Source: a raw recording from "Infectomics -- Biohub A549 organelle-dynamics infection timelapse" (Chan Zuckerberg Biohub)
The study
Live A549 human lung adenocarcinoma cells carrying fluorescent reporters were filmed in 3D on Mantis, a correlative label-free and light-sheet microscope, under three conditions: uninfected, dengue virus (MOI 5) and Zika virus (MOI 5), with 81 fields each. The collection records organelle and cell dynamics during infection.

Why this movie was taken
It is one of the Zika virus fields (MOI 5), not chosen for what it shows and possibly uneventful. Left panel: fluorescence, green = CAAX-mScarlet (plasma membrane), magenta = H2B-IFP (nucleus). Right panel: label-free phase of the same field, one plane. No channel reports which cells are infected. 11 frames, 120 min apart, from 5 h to 25 h after infection (taking the archive's 'hours post perturbation' as the first frame); virus addition is not filmed. 0.260 µm per pixel. Fluorescence is a projection that may not span the cells' whole depth, reduced in size, shown with gamma 0.7 and fixed contrast; the brightest parts can saturate. Bleaching, drift and focus are not corrected. Fields of one well can overlap, so they are not independent replicates.

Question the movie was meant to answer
Do the shape, membrane, nuclei, phase texture or number of cells in a Zika virus-exposed field change between 5 h and 25 h, and if so, how and when?

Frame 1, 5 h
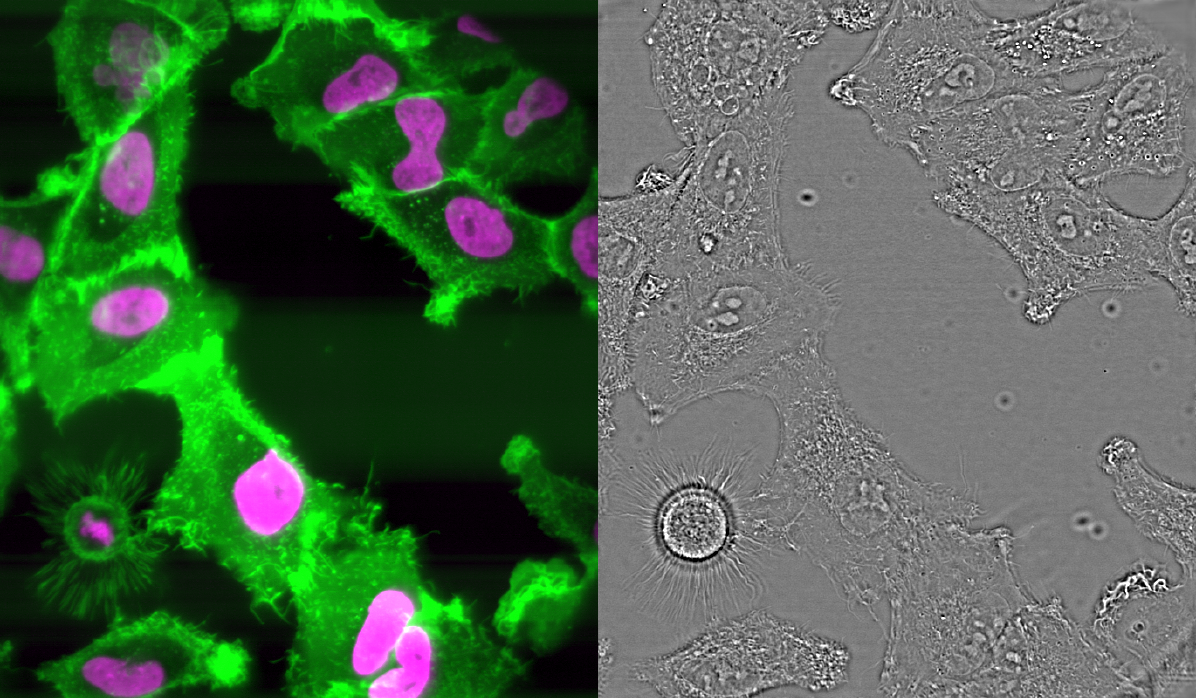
These A549 cells are lung epithelial-derived tumour cells that spread on the substrate, crawl, adhere to neighbours in loose islands and divide about once a day. CAAX-mScarlet is anchored by its lipid tail to the inner face of the plasma membrane, so it outlines ruffles, filopodia and cell contacts, while H2B-IFP sits in nucleosomes and reports chromatin. Zika virus is known from other work to enter by endocytosis and copy its RNA on remodelled ER membranes in the cytoplasm, with progeny usually released from roughly 12 to 24 h. The movie asks whether that burden shows up as rounding, vacuoles, altered nuclei or cell loss. No reporter marks infection, so any one cell's status is unknown.

At 5 h most cells look healthy and active. They are flat, with membrane-rich, spiky edges facing open substrate, and phase shows distinct nucleoli. One cell has rounded up for mitosis: its H2B is condensed into a compact, irregular mass, and radiating retraction fibres still tether it to the substrate. Several nuclei are already irregular, including a dumbbell-shaped one and a crowded bright group, probably reflecting the variable ploidy of this line. The uppermost left cell has a dim nucleus broken into lobes, with several round bodies that look like vesicles in phase but contain H2B. They are probably nuclear buds or micronuclei from an earlier faulty mitosis, so segregation errors are present at the start and need not be due to virus.

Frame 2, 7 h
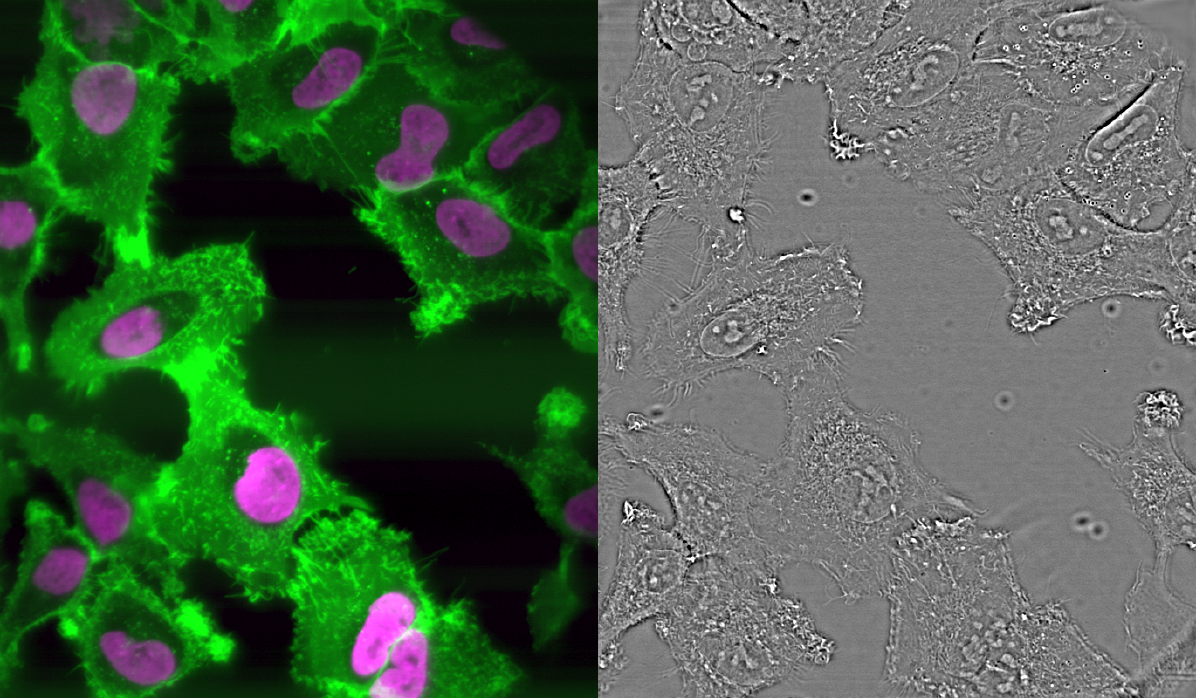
The mitotic cell has divided, but its chromosomes did not part cleanly. Where it stood rounded there are now two flat cells with decondensed nuclei; one nucleus is drawn to a point, and a fine H2B thread links it to the other. That looks like a chromatin bridge, DNA still joined between the sisters after anaphase, and it makes entry of a cell from outside the field unlikely, although division itself fell between frames. The sisters have nonetheless respread within two hours, so adhesion recovers quickly.

The island is also loosening by crawling. The upper left cell has drawn away from the cell below, and their broad contact has narrowed to a membrane-rich bridge, probably overlapping or folded membrane that still adheres. The lower cell has extended into the gap, with short CAAX-rich protrusions covering its front and its nucleus set toward the rear, as is common in migrating cells.

The dumbbell nucleus has shortened and its waist has widened, so my earlier appeal to ploidy was too strong: at least this shape is changeable, probably through cytoskeletal squeezing. I see no clear rounding, vacuolation or death attributable to Zika virus.

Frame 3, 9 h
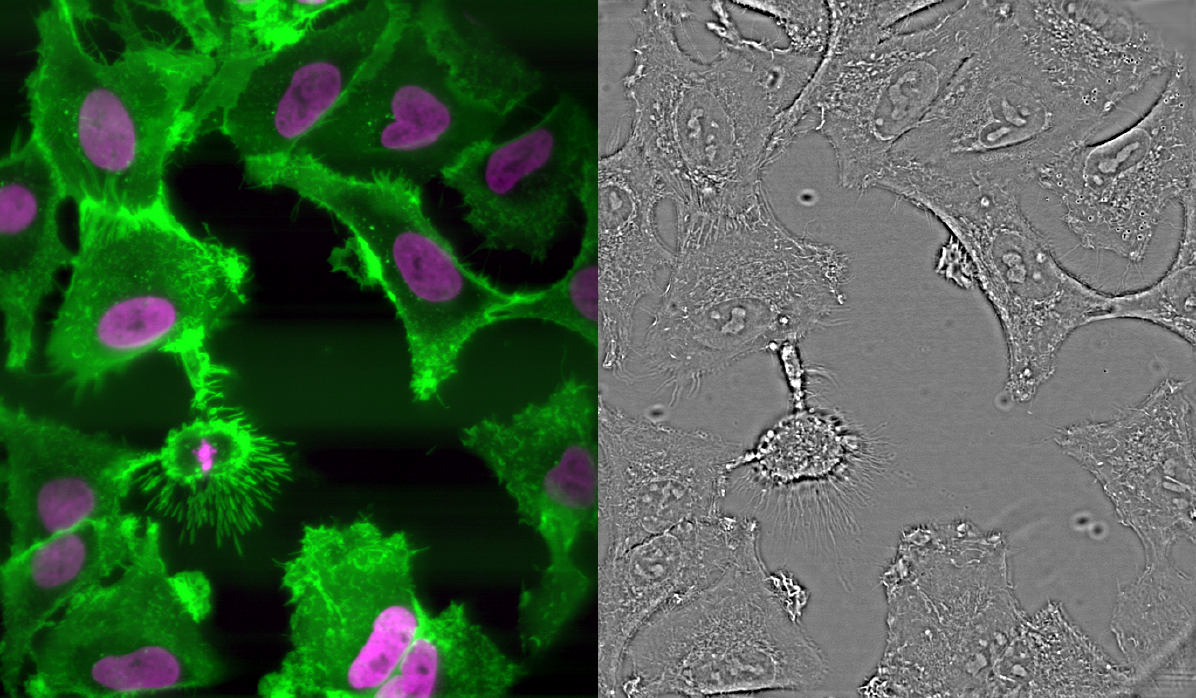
The central cell, which was flat with a bright, notched nucleus at 7 h, has entered mitosis. Its H2B is now a short, dense bar with a few ragged projections in a cleared cell centre, suggesting late prometaphase or metaphase seen edge-on, with some chromosomes perhaps not yet aligned. The cell body has rounded as cortical actomyosin tension and osmotic pressure presumably rose. Dense CAAX-rich retraction fibres mark its former footprint and probably keep it anchored; in other cells they help orient the spindle and guide respreading. A thin membrane tether still joins it to the cell above. The chromosome bar and fibres argue against virus-induced rounding, though they do not show whether this cell is infected.

The contact I described as loosening has broadened again into interlocking membrane fingers, so that separation was transient. The cell at the upper right of the gap has stretched into a long, narrow form, and the former dumbbell nucleus is now compact and notched. These changes fit ordinary crawling; I see no clear cytopathic effect.

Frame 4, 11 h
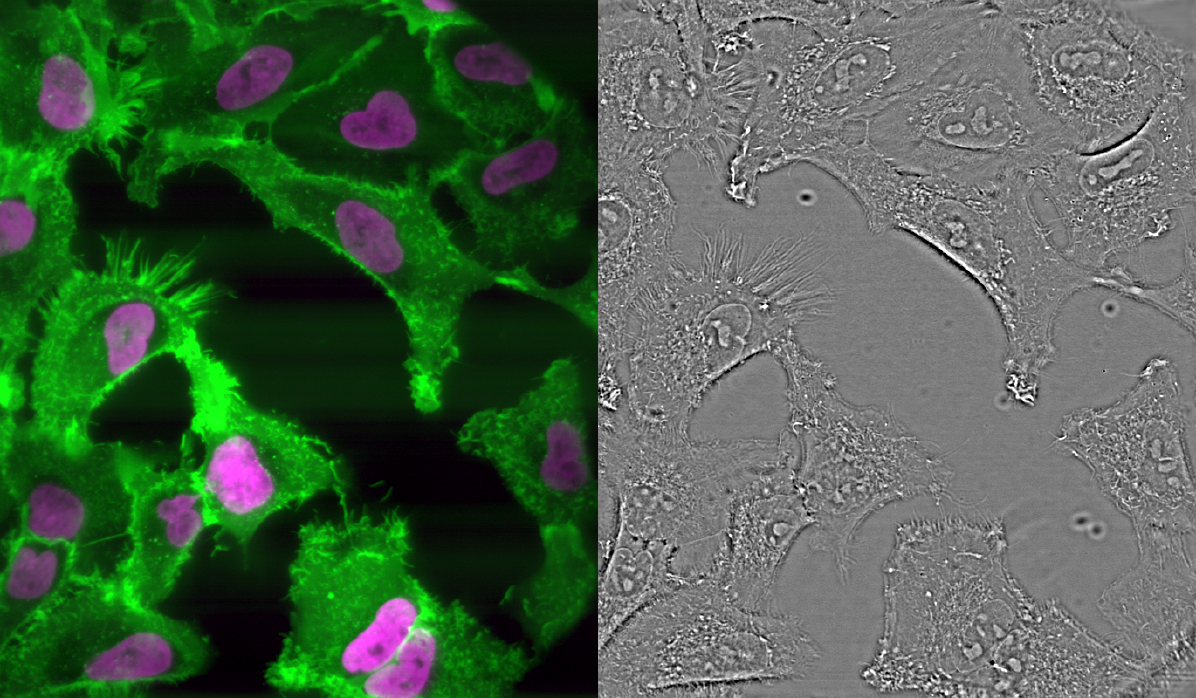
The mitotic cell has divided unequally, and its daughters have respread within two hours, as in the earlier division. Where it stood rounded there are now two flat cells with decondensed chromatin, lying on either side of the former chromosome bar, as its orientation predicts. A thin H2B strand runs between their nuclei and is probably a chromatin bridge, which ties them together as sisters although anaphase was not captured. One nucleus is large and bright, the other small, dimmer and lobed, with only about a fifth as much projected H2B signal; together they hold roughly what the mother showed at 7 h. Uneven chromosome segregation is the likeliest explanation, perhaps linked to the ragged chromosomes at 9 h. It is not specific to Zika virus. The tether to the cell above has become a broad, CAAX-rich bridge.

That upper cell has lost the contact I described as re-formed. Its former front has withdrawn, leaving long membrane fibres over the vacated ground, probably retraction fibres still held by adhesions, and its nucleus has turned upright. Repolarisation of its actomyosin could explain both. Nucleoli remain distinct, and I see no clear vacuolation or death.

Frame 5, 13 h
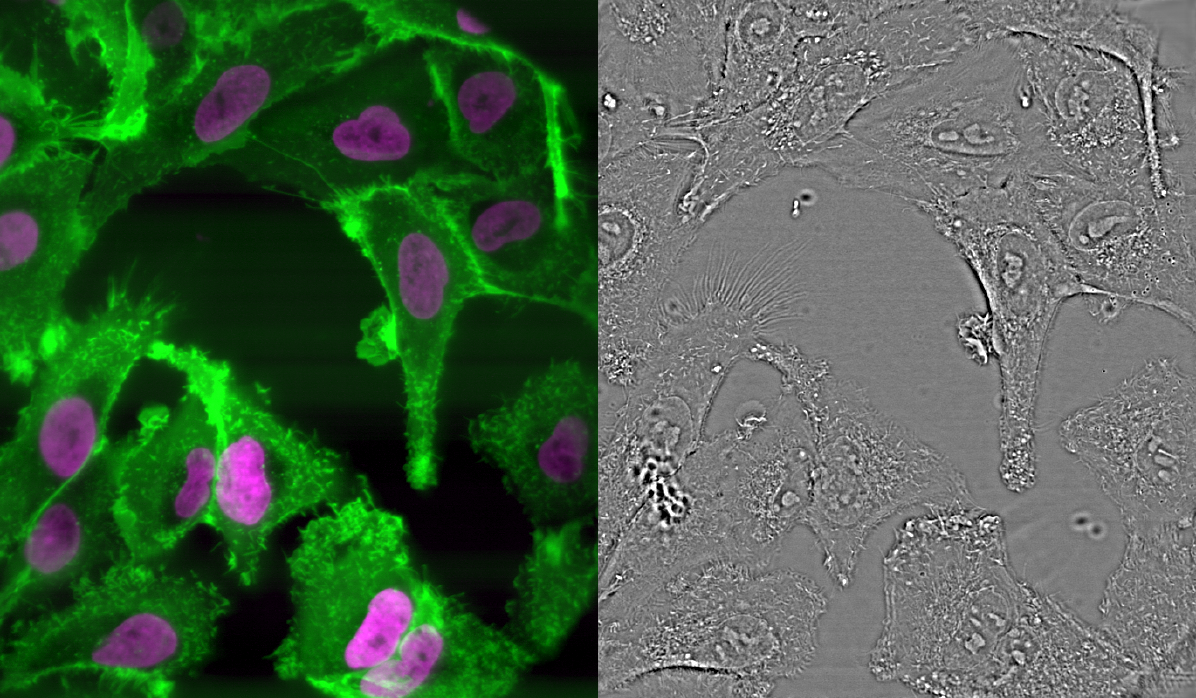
The cells around the gap are repolarising and crawling, so the island is being rearranged rather than breaking down. The elongated cell on the gap's right has withdrawn its long upper process and pushed its lower one further into open ground. Its nucleus has moved the same way, so the lower process now probably leads. On the opposite side, the retracting cell's nucleus appears to have continued back from the gap, leaving fine retraction fibres that phase shows most clearly.

The small-nucleus cell has spread beneath the CAAX-rich bridge and against its large-nucleus sister. Its nucleus has smoothed from lobed to elongated, so lobing alone is weak evidence for missegregation. The size inequality persists, however, and that still fits an uneven division. The two nuclei now lie side by side across a CAAX-rich border, too close to show whether the chromatin strand between them survives.

A dense granular cluster has appeared in phase near the retracting cell's nucleus, without matching CAAX or H2B signal. It could be vesicles, lipid or overlying debris, and I cannot attribute it to Zika virus. I see no clear rounding or nuclear fragmentation.

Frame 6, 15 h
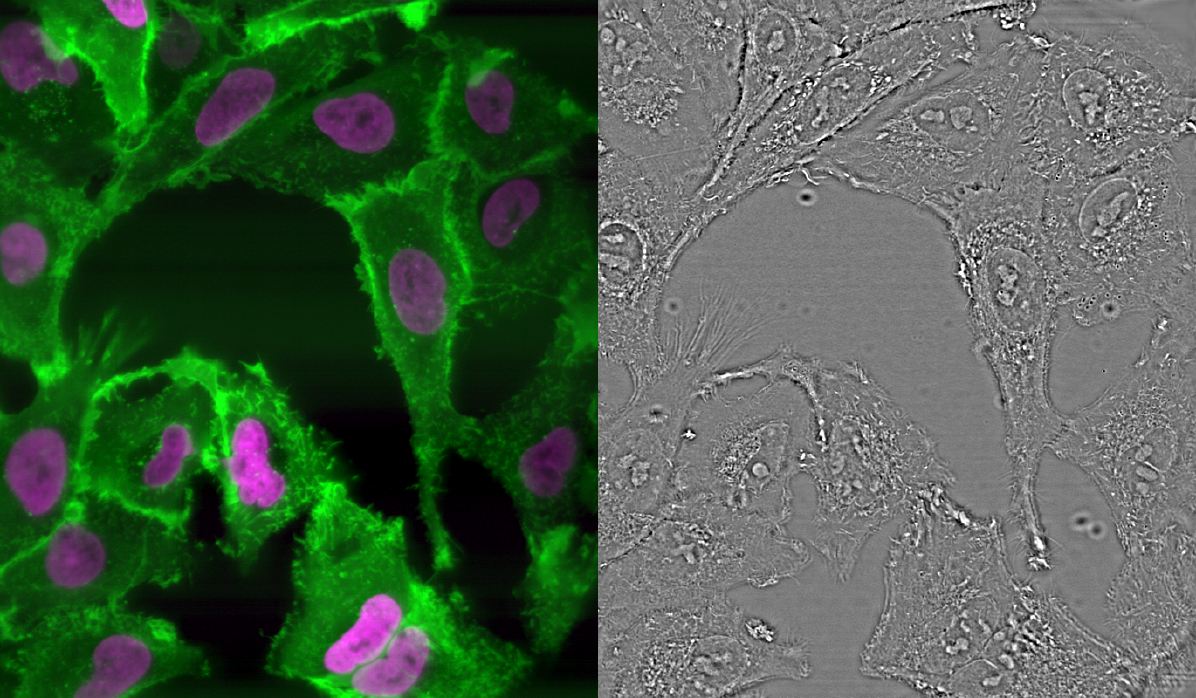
The central sisters are moving apart but remain joined by chromatin. The small-nucleus cell has spread under the arch, filling most of the hole there, and a cleft has opened below its contact with the large-nucleus cell. Across the space between the two nuclei, a fine H2B strand about 7 µm long runs from a pointed corner of the small nucleus to the waist of the large one, so the bridge has survived four hours or more of spreading. The CAAX-rich bridge above has thinned to a curved band, as if stretched.

The large nucleus has changed most, from a smooth oval to a narrow, waisted form with a knobbly lower end and bright H2B specks. Nuclei joined by chromatin bridges are known from other human cells to be under tension (PMC12528419), so a pull at the strand could contribute to the waist, as could cytoskeletal squeezing or a weak lamina. The chromatin is not clearly condensed or fragmented, so this is not evident mitosis or apoptosis, nor a Zika-specific sign.

The elongated cell has lengthened its lower process and touched its right-hand neighbour. Its nucleus barely followed and the process has thinned, so my view that this end leads is less secure.

The dense granular cluster has gone, favouring loose debris over vesicles. I see no clear cytopathic effect.

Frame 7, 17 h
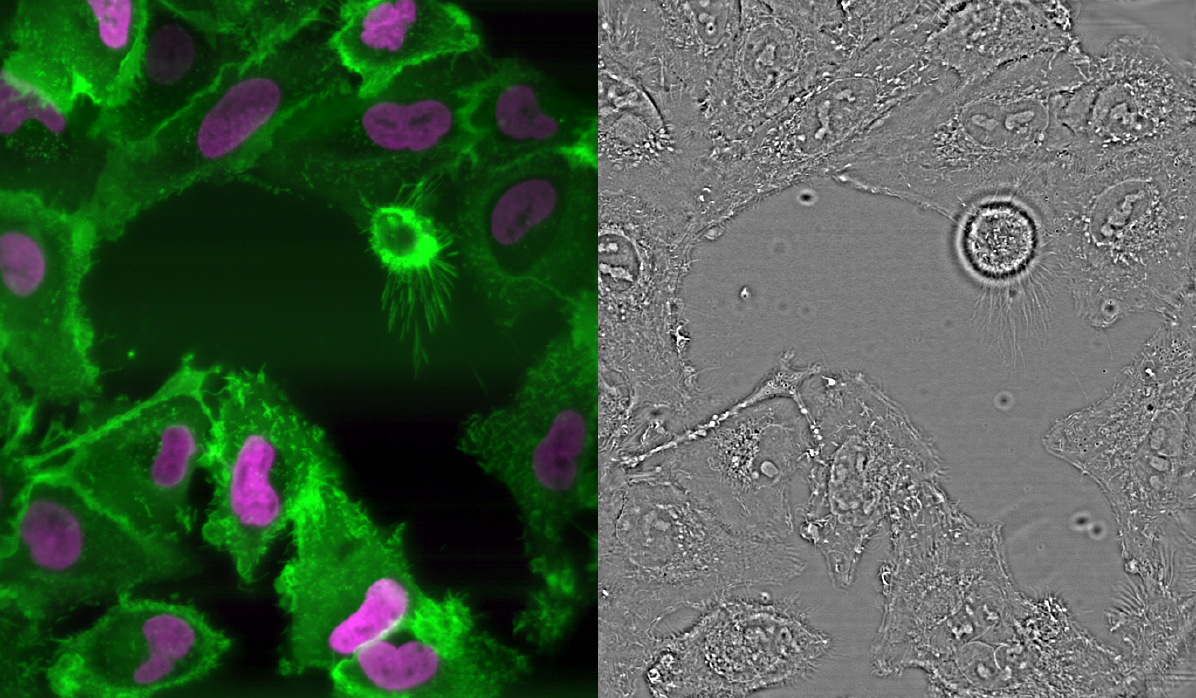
The elongated cell right of the gap has drawn in both processes and rounded up, so the open ground there has widened again. It is now a phase-dense sphere with a CAAX-rich rim, and retraction fibres mark the ground it gave up, mostly along its former lower process, so its contact with the right-hand neighbour is lost. Mitotic entry is the likeliest cause, given the similar anchored rounding seen earlier. However, no H2B mass is visible, only two minute specks over a faint haze. The chromosomes may sit above the projected depth in this taller cell, but early death or virus-induced rounding cannot be excluded; respreading would favour mitosis.

The large waisted nucleus has become a smoother bean shape without its knobbly end, which favours reversible deformation over a lasting lamina defect. The fine H2B strand still joins it to the small nucleus, so the segregation fault itself persists. Its cell now adheres broadly to the neighbour below. The retracting cell has probably crawled out of the field, leaving the arch pulled into a straight membrane band. I see no vacuolation among the spread cells.

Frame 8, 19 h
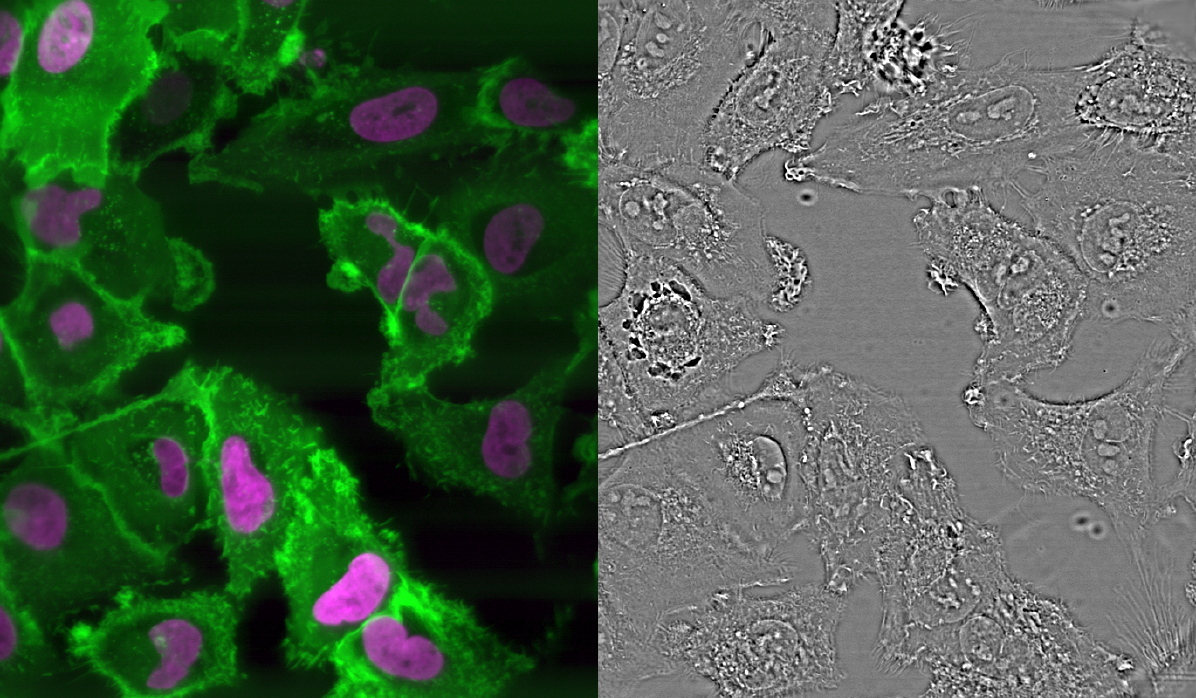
The rounded cell has respread, and two neighbouring nuclear groups, parted by a CAAX-rich line like a new cell boundary, occupy its place. Together they hold about as much H2B signal as the elongated cell's nucleus did at 15 h, which favours the mitosis I suspected at 17 h over death, though anaphase was missed. Both nuclei are dim and strongly lobed, so chromosomes may have lagged or the nuclear envelope may have reformed unevenly. The right-hand neighbour has extended toward them and made contact.

Two cells now depart from the earlier picture. On the gap's left, a spread cell has a ring of coarse, phase-dark bodies around a small, angular nucleus. These could be vacuoles, lipid droplets or lysosomes. Zika virus is known to cause ER-derived vacuoles in other cells (PMC6971992), so this is the first plausible cytopathic sign, but stress is equally possible. At the top, a contracted, dense granular cluster bristling with fine fibres contains only small H2B fragments. It looks like a cell dying with a broken nucleus rather than a second vacuolated cell, and nothing shows whether virus caused it. Most neighbours remain spread with distinct nucleoli.

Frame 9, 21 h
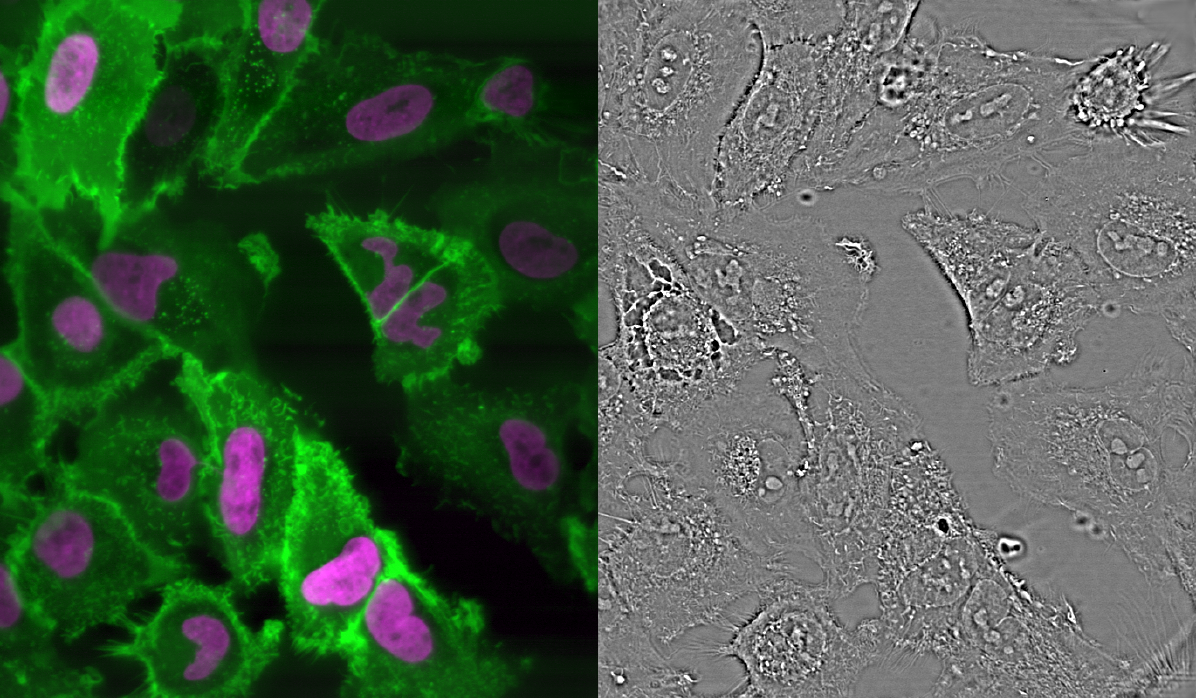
The central sisters are still joined by chromatin ten hours after they were first seen apart. The small nucleus has a pointed tip, and a thin H2B strand runs from it to the large nucleus, as at 11 h and 15 to 19 h; no membrane fibre of matching shape follows it. A chromatin bridge from faulty anaphase is therefore the best reading, and it supports the uneven division. The lobed pair right of the gap remains lobed and parted by its CAAX-rich boundary, so slow nuclear rounding after mitosis is not a sufficient explanation.

The dark-ringed cell remains spread; its bodies form a broader perinuclear network, while its nucleus has become smooth and oval. That argues against imminent apoptosis but keeps virus-induced vacuolation possible. The granules to one side of the small nucleus, present since about 15 h, are now a compact cluster. Zika replication vesicles gather on one side of the nucleus in A549 cells (PMC13288479), but lysosomes and other organelles can gather there too.

At the top, only a small dark cluster remains, without H2B. The spread cell beside it has an intact nucleus and is probably a neighbour that moved in, since the dying cell's chromatin was already in pieces. The upper-right cell is contracting onto thick retraction fibres without condensed H2B, whereas the cell left of the gap has spread a thin lamella into it.

